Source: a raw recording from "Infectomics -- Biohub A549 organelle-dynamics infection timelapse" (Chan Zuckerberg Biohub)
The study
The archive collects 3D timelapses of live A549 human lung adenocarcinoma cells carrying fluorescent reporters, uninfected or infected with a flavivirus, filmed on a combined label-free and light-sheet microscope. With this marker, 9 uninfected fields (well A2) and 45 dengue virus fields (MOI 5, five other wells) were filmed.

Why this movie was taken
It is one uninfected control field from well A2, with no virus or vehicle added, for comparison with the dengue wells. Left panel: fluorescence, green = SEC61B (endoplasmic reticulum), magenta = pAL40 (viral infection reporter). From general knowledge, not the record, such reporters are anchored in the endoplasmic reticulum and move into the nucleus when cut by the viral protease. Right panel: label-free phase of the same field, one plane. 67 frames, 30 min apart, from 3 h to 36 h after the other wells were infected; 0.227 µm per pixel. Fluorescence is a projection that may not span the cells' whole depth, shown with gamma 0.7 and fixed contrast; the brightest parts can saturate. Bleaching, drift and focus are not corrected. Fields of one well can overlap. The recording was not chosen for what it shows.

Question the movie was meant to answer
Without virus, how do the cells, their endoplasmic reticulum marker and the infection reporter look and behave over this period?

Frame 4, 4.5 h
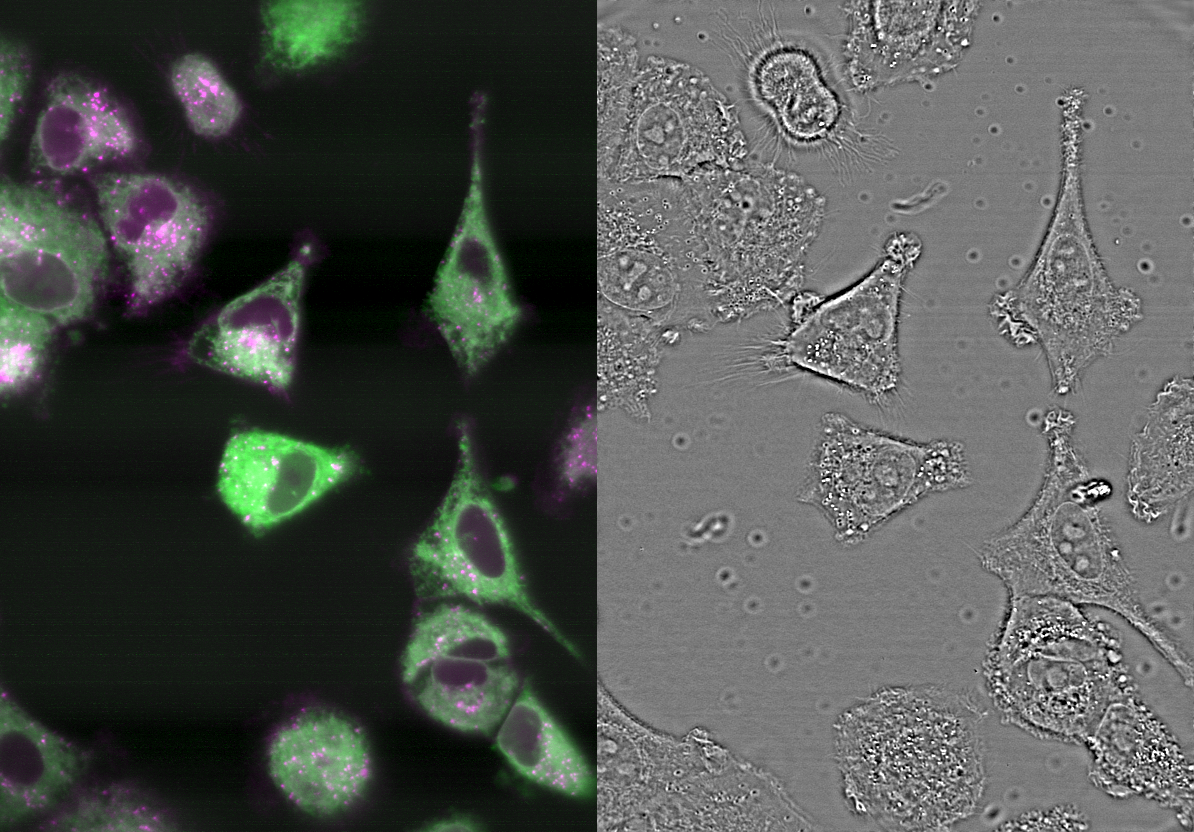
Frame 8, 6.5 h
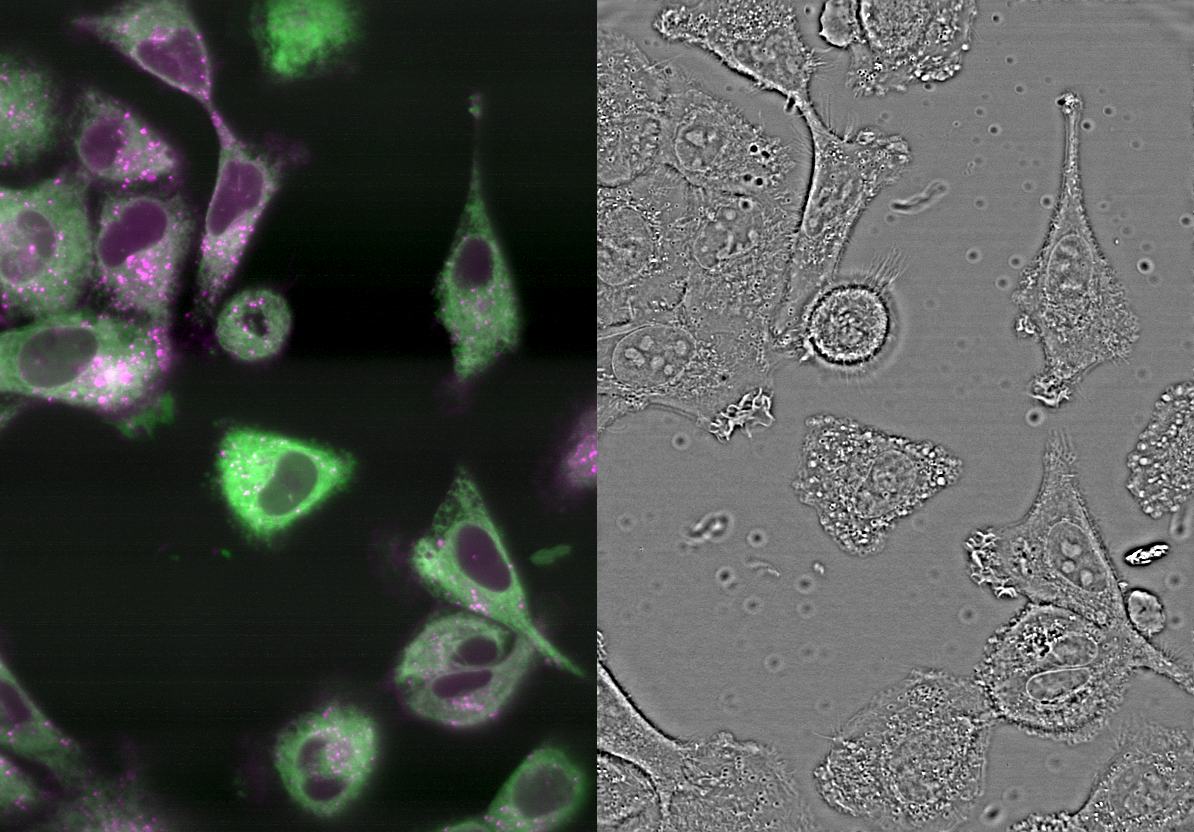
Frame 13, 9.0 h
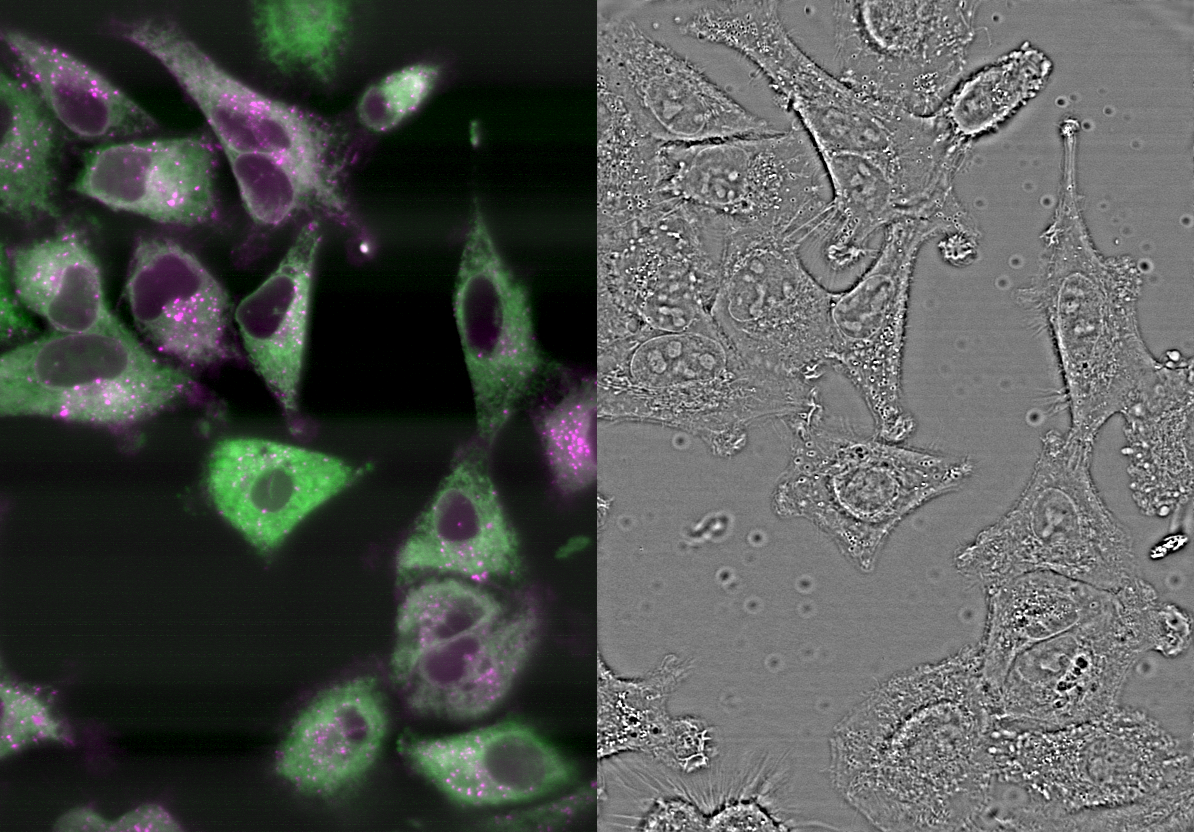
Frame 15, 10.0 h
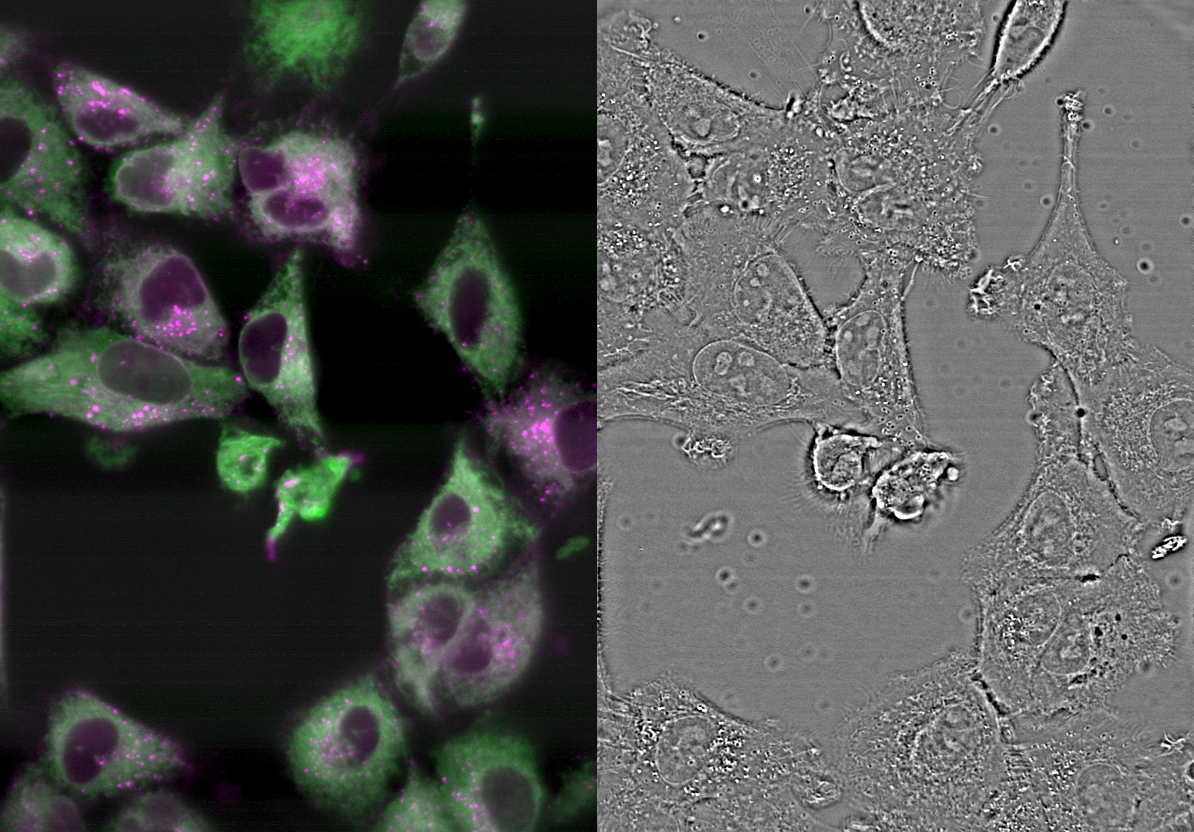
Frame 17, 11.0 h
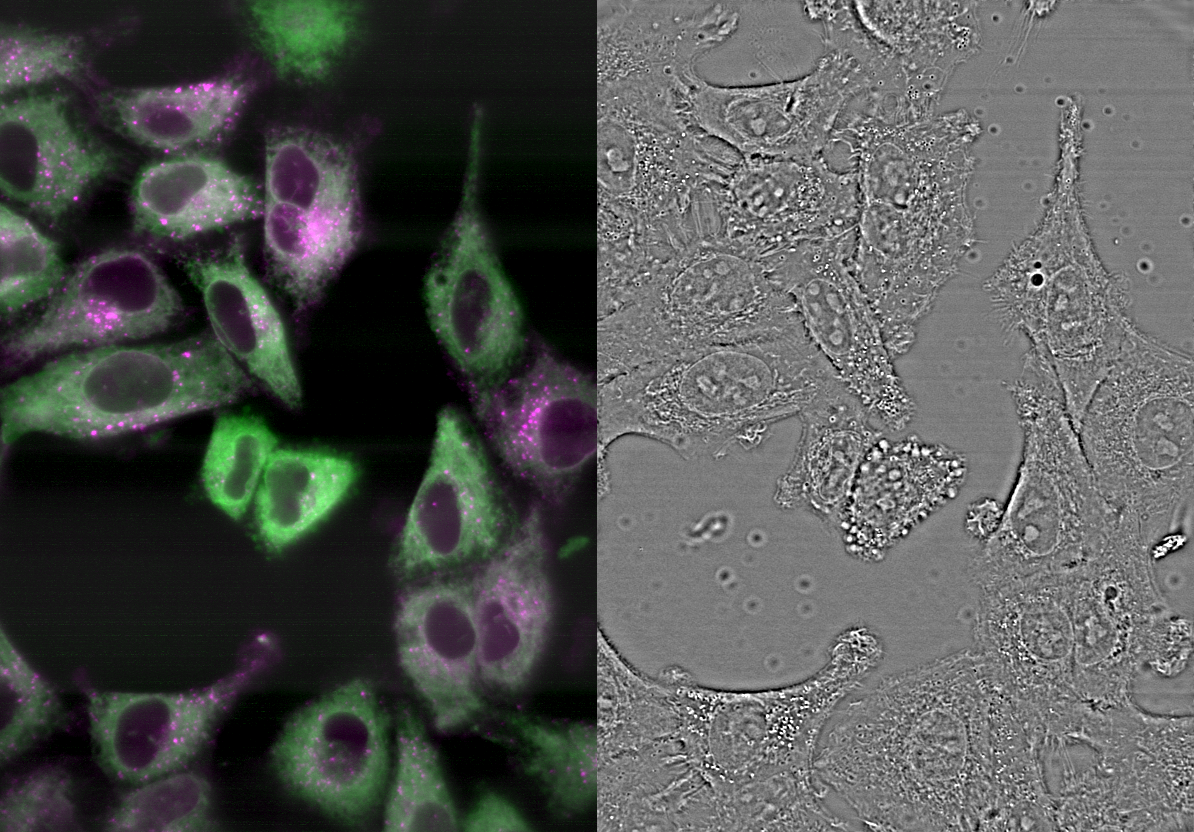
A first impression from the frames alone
Sisters that had separated and flattened merge back hours after cleavage and stay as one undivided binucleate cell. Seen: the cell cleaves at 4.5 h. By 6.5 h the daughters are spread and far apart, joined only by a thin neck containing SEC61B and pAL40. By 7.5 h their nuclei abut. A SEC61B-lined border persists to about 10 h and is gone by 11 h, and one ER net with one pAL40 cluster then encloses both nuclei to 36 h. Established: cytokinesis failure often shows as furrow or bridge regression. Inference: the daughters had respread and pulled apart before the bridge reopened, so this would be a late regression, or a fusion of sisters, rather than early furrow failure. The border lasting hours after contact suggests gradual membrane loss. The cell shows no division for about 31 h, longer than the cycles that can be followed here (about 20-24 h), which fits but does not prove tetraploid arrest.

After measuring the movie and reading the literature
Separated sister cells merge back into one
In one dividing, untreated lung cancer cell, the two daughters flattened and pulled apart but stayed in contact through a thin strand, which then widened until they appeared to share one cell body with two nuclei, with no further division seen before filming ended.

The deciding tests, a membrane or midbody label and a 3D stack, are not available, and the one mixing test I could run, the reporter-to-ER ratio of the two lobes, did not equalise. What follows concerns one pair in one movie.

In this uninfected control field one A549 cell furrows at 4.5 h. For about 1.5 h its daughters behave like an ordinary pair: each flattens, rebuilds a nucleus and moves away. They stay in contact. Phase shows a blebbed contact in frame 5 and a thin strand in frames 6 and 7, with a bright bead at 6.0 h. SEC61B in the gap is then at background and pAL40 shows only a faint thread.

At 6.5 h the strand opens. Relative ER signal in the neck goes from 0.10 at 6.0 h to 0.45 at 6.5 h and 0.72 at 7.0 h; its width goes from unmeasurable to 1.3, 2.0, 2.7 and 4.5 µm by 8.0 h (at a stricter level it opens only at 7 h). The nuclei come together, and one ER network and one pAL40 cluster surround both until 36 h, with no division seen. The observation stands.

One part of the first reading does not. The line between the nuclei was taken as a cell border slowly lost by 11 h. ER already runs round its end at 8 h, and the line returns when the nuclei touch much later, so it is better read as two nuclear envelopes side by side.

Could the data format have produced this? The projection can hide a thin membrane or overlay two cells, and 30 min sampling can miss a brief separation. It is unlikely to create an ER-filled neck on bare glass. After 7.5 h the measure does not discriminate: sisters that only abut reach 0.76, although they later show a gap. The early neck and the lasting union carry the case.

Late regression of an unsevered bridge is the best explanation (about 85%, inferred). Fusion after abscission and persistent apposition remain possible. The cause is untested: there is no DNA label, and a stationary dark bar near the cleavage plane may be debris or an optical mark. Arrest is not shown by one cell.

There was no second clear case in five other movies, scanned coarsely, and one ambiguous pair. The record is silent. The phenomenon is known: in human bronchial and mesothelial cultures bridges regress hours after furrowing, and 0.92% and 7.19% of untreated divisions end binucleate (PMC5355243); mammary cells with chromatin bridges do so 4.6-12 h after anaphase (PMC3343085). What remains is one clear example with an ER marker, and a warning that a binucleate cell can arise without virus in these controls.

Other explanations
(a) Fusion of sisters after completed abscission (about 8%): not excluded without membrane or midbody labels; a re-made contact could look like the strand. Contact in every frame before widening argues against it.
(b) Two intact cells closely apposed or overlapping in projection (about 7%): the unequal R/G ratio allows it, and ER signal cannot show the membrane. Against: a 1.3-2 µm ER-filled neck on bare glass, then one shared ER and one pAL40 cluster for about 26 h, whereas the control pair that only abuts separates visibly.
(c) Cause of failure, whichever of these holds: chromatin in the bridge (a known cause; no DNA label) or a stationary dark bar near the cleavage plane in phase, debris or an optical mark. Untested.
(d) Tetraploid arrest: about 31 h without division in one cell fits but does not show it.
(e) Viral fusion: no virus was added to this well.

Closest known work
NEAREST, PMC5355243 (opened at matched passages): live imaging of human bronchial epithelial (HBEC) and mesothelial (MeT5A) cells. Cytoplasmic bridges regress to give binucleate cells, scored as bridge disappearance and start of cytoplasmic fusion of daughters, at 165 ± 111 and 354 ± 376 min in asbestos-treated cells. Untreated divisions also binucleate (0.92% and 7.19%). Same: outcome, hours-scale timing, occurrence without treatment. Differs: timing given for treated cells; no A549 and no ER marker in what I read. Left as new: only an example in A549 with an ER marker.
PMC3343085 (opened at matched passages): human mammary cells with persistent chromatin bridges binucleate 4.6-12 h after anaphase by furrow regression. Same outcome, later, known chromatin cause.
PMC4830538 (opened at matched passages): states that without abscission daughters may fuse back into one cell.
PMC5438690 (opened at matched passages): binucleation in spheroids and 2D cultures, usually earlier failure.
PMC13147676 (opened at matched passages): spontaneous cytokinesis failure in mouse fibroblasts.
PMC4910772 (abstract only): binucleation by carbon nanotubes.

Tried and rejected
First neck measurement discarded: several seeds fell off the cytoplasm; redone.
R/G ratio as a mixing test: did not equalise (upper 0.76-0.95, lower 0.98-1.74 at 6.5-9.5 h). Weak, because boxes contain puncta, but it counts against rather than for.
Second case in field_A_2_002001 (upper pair, frames 22-67): daughters separate, nuclei abut, neck 0.9-1.4 in frames 44-52, then 0.36-0.6 with two lobes. Frame 40 (2.87) is a poor reference box. Ambiguous, not counted.
Candidate in field_A_2_002000: neighbours that touch and separate again.
Lower-right pair of the main movie at 3 h: two cells that spread side by side, not a merger.
No failure rate computed.

